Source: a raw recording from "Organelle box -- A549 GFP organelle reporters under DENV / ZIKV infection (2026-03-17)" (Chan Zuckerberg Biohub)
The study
Live A549 human lung adenocarcinoma cells, each well carrying one GFP-tagged marker (NPM1, H2BC21, ACTB, SLC3A2 or G3BP1), were imaged in 3D on a spinning-disk confocal, uninfected or with Dengue or Zika virus. For this marker, the listed movies are uninfected (wells A4, B4) or Dengue (well C4).

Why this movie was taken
It is one of many fields collected as a no-virus reference for the infected wells; it was not chosen for what it shows. Left panel: GFP-tagged SLC3A2, a plasma membrane marker, as a maximum projection that may not span the full cell depth (gamma 0.7, fixed contrast, brightest parts can saturate). Right panel: label-free phase of the same field, one plane, reconstructed from brightfield. 0.353 µm per pixel. Only 5 frames, at 0, 6, 12, 18 and 24 h after the first frame, so cells can move, divide or detach unseen between frames. No correction for bleaching, drift or focus was added. Fields of one well may overlap and are not independent replicates.

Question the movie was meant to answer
Without virus, do the cells' number, shape, arrangement and SLC3A2 signal change over 24 h, and how, as a baseline for infected wells?

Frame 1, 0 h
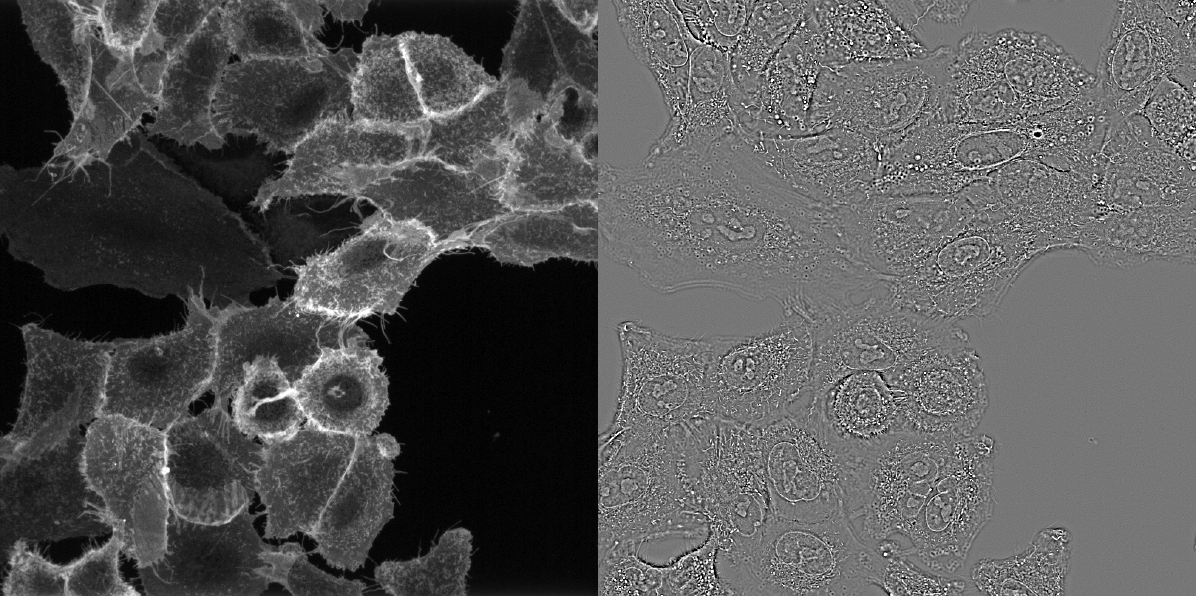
These are A549 lung carcinoma cells, epithelial cells that spread, crawl and divide on the substrate while keeping contact with neighbours. SLC3A2 (CD98 heavy chain) is a single-pass glycoprotein that, in other work, escorts amino acid transporters such as LAT1 and xCT to the surface and supports integrin signalling [PMC10562705]. Its GFP tag therefore outlines the plasma membrane and its folds. This uninfected well asks how much growth, movement and marker change 24 h brings without virus.

At the start the cells form a subconfluent, connected sheet, with a little over a fifth of the field still bare substrate. SLC3A2 marks short surface ridges or microvilli and fine filopodia or retraction fibres at free edges. Longer membrane strands bridge neighbouring cells. Contacts are brightest, probably because two membranes meet there and upright membrane adds up in the projection, so enrichment at junctions is not proven.

Most cells are flat, with intact nuclei and prominent nucleoli in phase, consistent with interphase. Two flat upper cells share a long, straight, bright border. Two compact cells touch at the free edge, one spread like a fried egg, the other smaller and raised; the brightest band crosses the smaller cell and is probably a fold or an overlying edge. They could be recent daughters or simply less spread neighbours. One very broad cell and at least two nucleated cells beside it carry a much weaker signal, suggesting lower tagged-protein expression or fewer membrane folds. I see no clear mitotic figure or widespread death.

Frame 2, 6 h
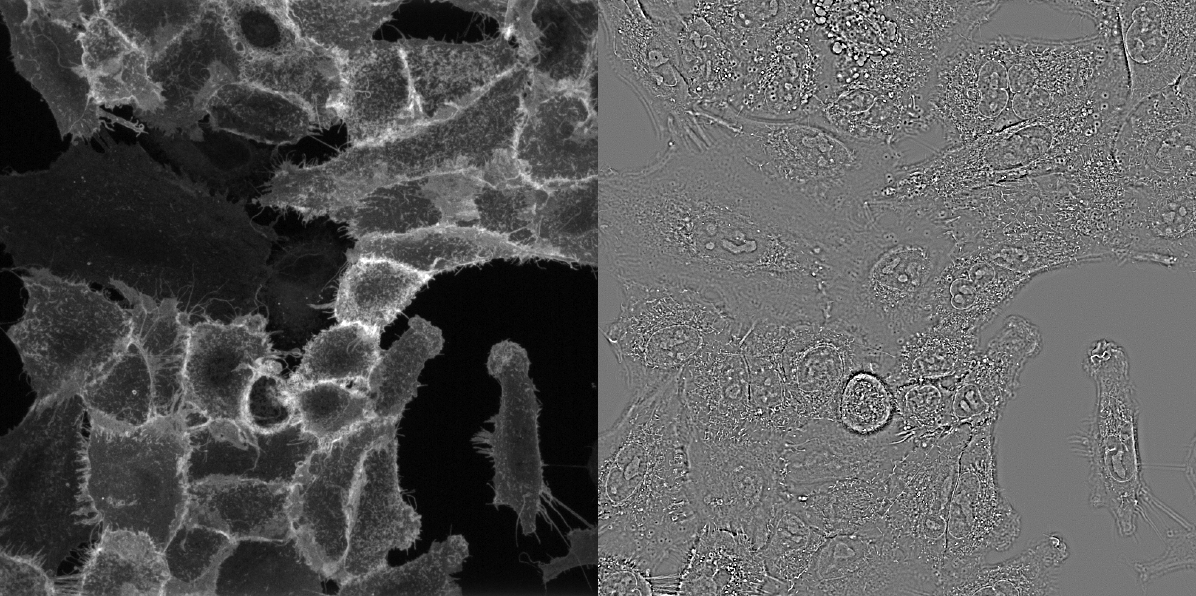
The sheet is expanding over open substrate by crawling while staying connected: bare ground falls from a little over a fifth of the field to about an eighth. Cells below the broad, weakly labelled cell have advanced some 16–19 µm and now meet or overlap its edge, closing much of the gap there, and their filopodia or retraction fibres reach onto it. An elongated cell has entered the larger open area. Its blunt, ruffled end and long fibres at the opposite end suggest polarised migration with trailing adhesions, although its origin and path are unseen.

A compact, round cell sits where the smaller of the earlier compact pair was. If it is the same cell, staying round at both time points argues against one ordinary mitosis and fits poor spreading or partial detachment; no nuclear outline is clear in it now, so mitosis at this moment is not excluded. Its former neighbour's place now holds two smaller, flatter cells, possibly daughters, but migration could explain them too.

SLC3A2 still marks contacts and surface protrusions, and the two flat upper cells keep their straight, bright border, so that contact has lasted at least 6 h. The broad cell stays dim, favouring persistently low tagged-protein expression. One cell in the upper sheet now contains conspicuous large vesicles in phase, perhaps vacuoles or lipid-rich organelles, showing that such cells can occur without virus.

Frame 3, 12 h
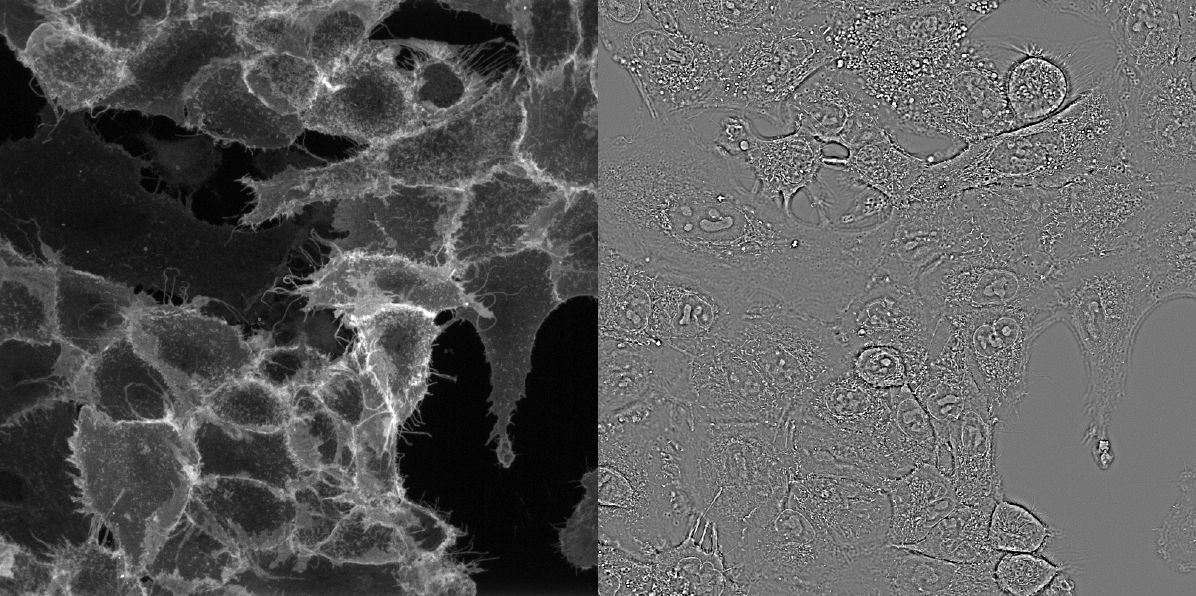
The sheet keeps remodelling by crawling, and contact with neighbours looks dynamic rather than fixed. The elongated loner is no longer isolated: a cell now joined to the upper sheet has its nucleus near the others and a tapering tail ending in a knob. This is probably the same cell, having crawled blunt end first and not yet retracted its rear, although a sheet cell extending outward is possible. Lower-sheet cells are more tightly packed, with long membrane strands overlapping neighbours.

One upper cell has rounded up, with retraction fibres radiating over the substrate, where one of the two cells with the straight, bright border sat. It may be entering mitosis, but no chromosome figure is resolved, and interphase cells losing adhesion also round up on such fibres [PMC10165398]. Two compact cells at the lower free edge could be daughters. The earlier round cell may persist as a compact, still raised cell nearby, smaller in outline, with an intact nucleus and bright nucleolus; that would fit poor spreading rather than mitosis.

Beside the broad cell, weakly labelled cells have pulled in. Where one flat nucleated cell lay at 6 h, two contracted cells are now joined by thin tethers, with bare gaps around them. This could be retraction, or a division followed by daughters still poorly spread. Expression is low in several cells here, so dark does not always mean empty.

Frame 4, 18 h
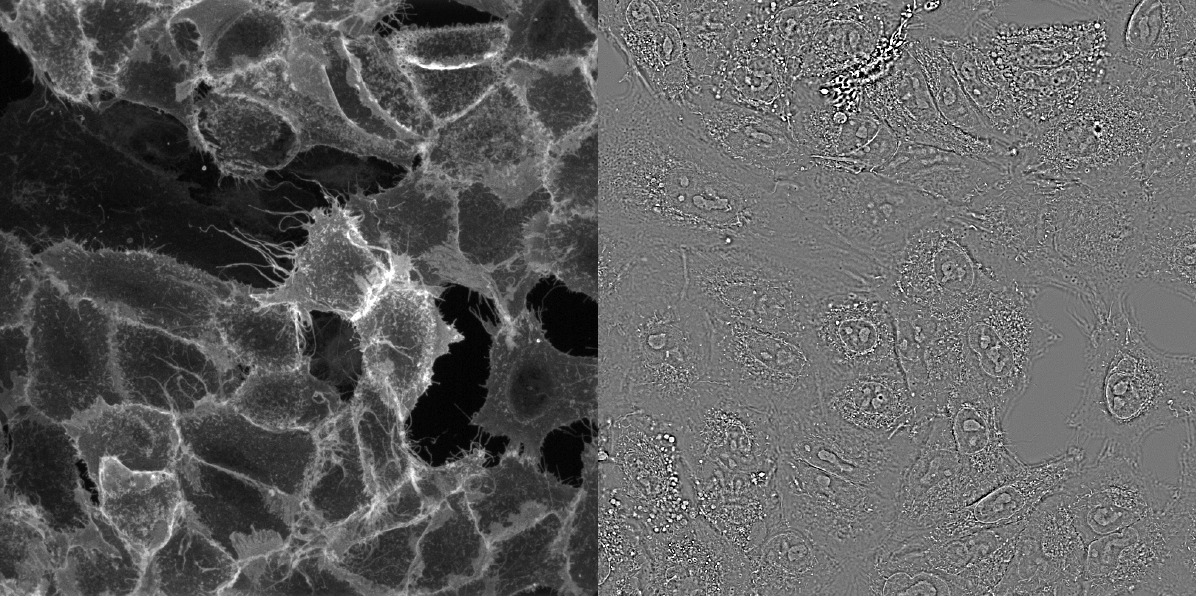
The sheet is closing its open substrate by spreading and probably division; only about 3% of the field is still bare, against a tenth at 12 h. Where the upper cell had rounded, two elongated, side-by-side cells, each with its own nucleus, now share a straight, very bright SLC3A2 border. They are probably its daughters, which supports the mitotic reading, although division itself was unseen. A similar border joined two cells in this place at 0 and 6 h, so the border alone does not prove division; the round cell could have respread against its old neighbour. The compact pair at the lower edge is no longer round; flatter cells there fit daughters respreading after division.

A spread, nucleated cell now occupies the main gap, joined to the upper sheet by a fibre-rich bridge and touching the lower sheet. If it is the tailed cell, it moved toward its tail, so my unretracted-rear reading is doubtful; a cell entering from the side is the alternative, and one was already at the field's margin at 12 h.

The weakly labelled cells that had contracted beside the broad cell are replaced by flat, nucleated, equally dim cells, and the gaps between them are covered, so the contraction was probably followed by respreading. SLC3A2 remains on borders and protrusions, and the broad cell stays dim. Phase shows vesicle-rich cells in the lower sheet, and a refractile strand among the upper cells that could be remnants of a dead cell or debris.

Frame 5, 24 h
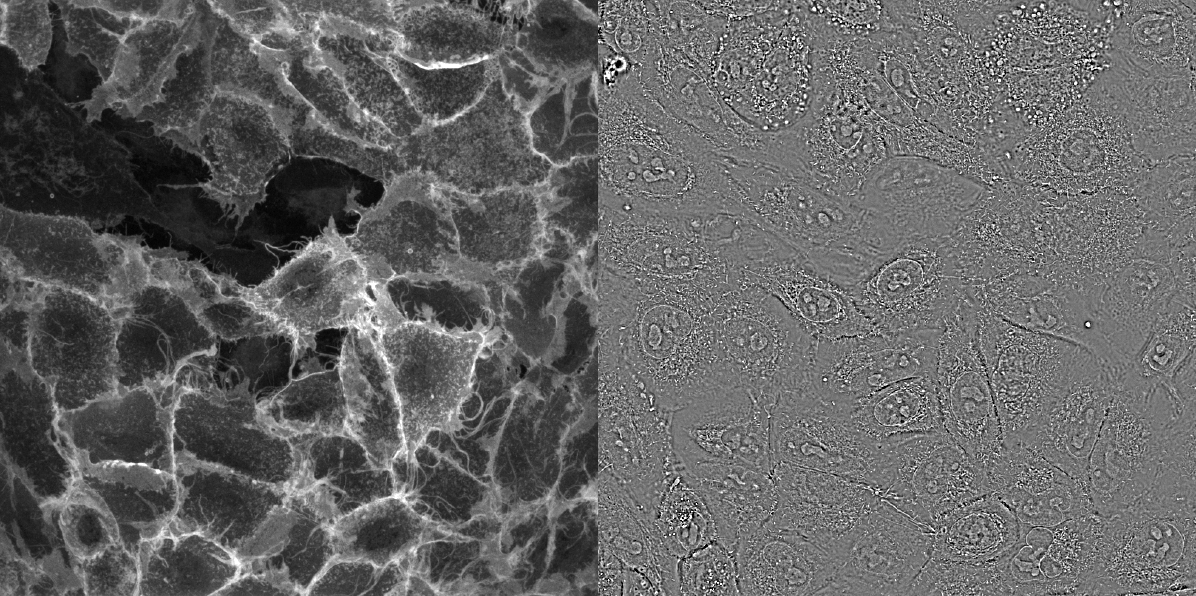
The sheet has sealed its main open gap, and within the field almost no bare substrate is left. Where one spread cell bridged the gap at 18 h, several flat, nucleated cells now meet, leaving only pinholes between their edges. Six hours allows crawling, spreading or an unseen division, so I can't assign their origins. Two of the central cells have become more polygonal, sharing a long straight border, as expected when neighbours crowd each other. Slack, curved fibres from one lie over adjacent cells, probably former free-edge protrusions.

The probable daughters still share their straight, bright SLC3A2 border, so that contact outlasts early respreading. In the dim region, phase shows nucleated cells, again arguing for low tagged-protein expression rather than bare substrate. The broad cell keeps one nucleus with a recognisable set of nucleoli in every frame, so it has probably not divided in 24 h; its signal is still weak, but brighter meshlike membrane now shows over or inside it. The refractile strand has gone, favouring loose debris, and vesicle-rich cells persist.

As a baseline, uninfected cells rise from roughly 34 to 50 visible nuclei over 24 h, pack more closely, exchange neighbours and keep SLC3A2 on borders and protrusions, with no widespread death. Mean signal over cell-covered ground is about a quarter higher than at 0 h, which crowding and overlapping membrane could explain. Infected wells should be compared at matched density.

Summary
Uninfected A549 cells hold together as an epithelial sheet while they crawl, spread and probably divide. SLC3A2, known from other work to chaperone amino acid transporters and support integrin signalling [PMC10562705], outlines their borders, ridges and protrusions here; its function was not tested. At 0 h, loosely joined flat cells border a large open area. By 6 h lower cells have closed a second gap beside the broad, weakly labelled cell, and an isolated, elongated cell occupies the large open area. At 12 h the lower sheet is more crowded, one upper cell has rounded on retraction fibres, weakly labelled cells have contracted, and a tailed cell extends from the upper sheet. At 18 h two cells with a straight, bright shared border lie where the round cell was, probably its daughters, and a spread cell bridges the gap. By 24 h flat, nucleated cells fill that gap. Division, spreading and migration, including entry from outside the field, probably all contribute, but six-hour intervals hide their shares. Weakly labelled cells remain, so dark regions are not necessarily bare.

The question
The movie answers this partly. Cell number in the field rises, from roughly 34 to 50 visible nuclei (by eye, uncertain by several because cells overlap), and immigration cannot be separated from division. Arrangement changes clearly: bare substrate falls from about 22% of the field to 13, 10, 3 and almost 0% at successive frames, as the sheet goes from a broad free edge (0–12 h) through bridging (18 h) to near-continuity (24 h). Shape varies throughout, with rounding at 12 h and more polygonal, crowded cells at 24 h. SLC3A2 stays on borders and protrusions in all frames. Mean signal over cell-covered ground ends about 25% above 0 h; three other uninfected fields, in two wells, also lose bare ground and rise by about 17–44%. More expression, overlap and upright membrane, or focus could each explain it, and per-cell amounts are unmeasured. These fields cannot by themselves establish any viral effect.

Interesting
First, weakly labelled cells beside the broad cell look contracted at 12 h, with gaps and tethers between them, whereas flat, weakly labelled cells cover much of that area at 18 and 24 h. This could be reversible retraction, division or replacement; confidence is moderate for the change, low for the cause. Ten-minute imaging with a nuclear marker would distinguish them, and SLC3A2 antibody staining would show whether total protein is also low.

Second, the probable daughters keep their bright border from 18 to 24 h, and phase shows coarse vesicles around them. Vesicle-rich cells may therefore still divide. But two cells shared a similar border in that place at 0 and 6 h, and a vesicle-rich neighbour lay beside the round cell at 12 h, so confidence is low without lineage tracking; lipid and lysosome dyes with frequent imaging would test it.

Third, long SLC3A2-labelled fibres persist over neighbours at 24 h after the gap closes. They may be leftover retraction fibres or active contacts. Their presence is clear, their role unknown; full-depth stacks, actin labelling and laser cutting could test for tension.

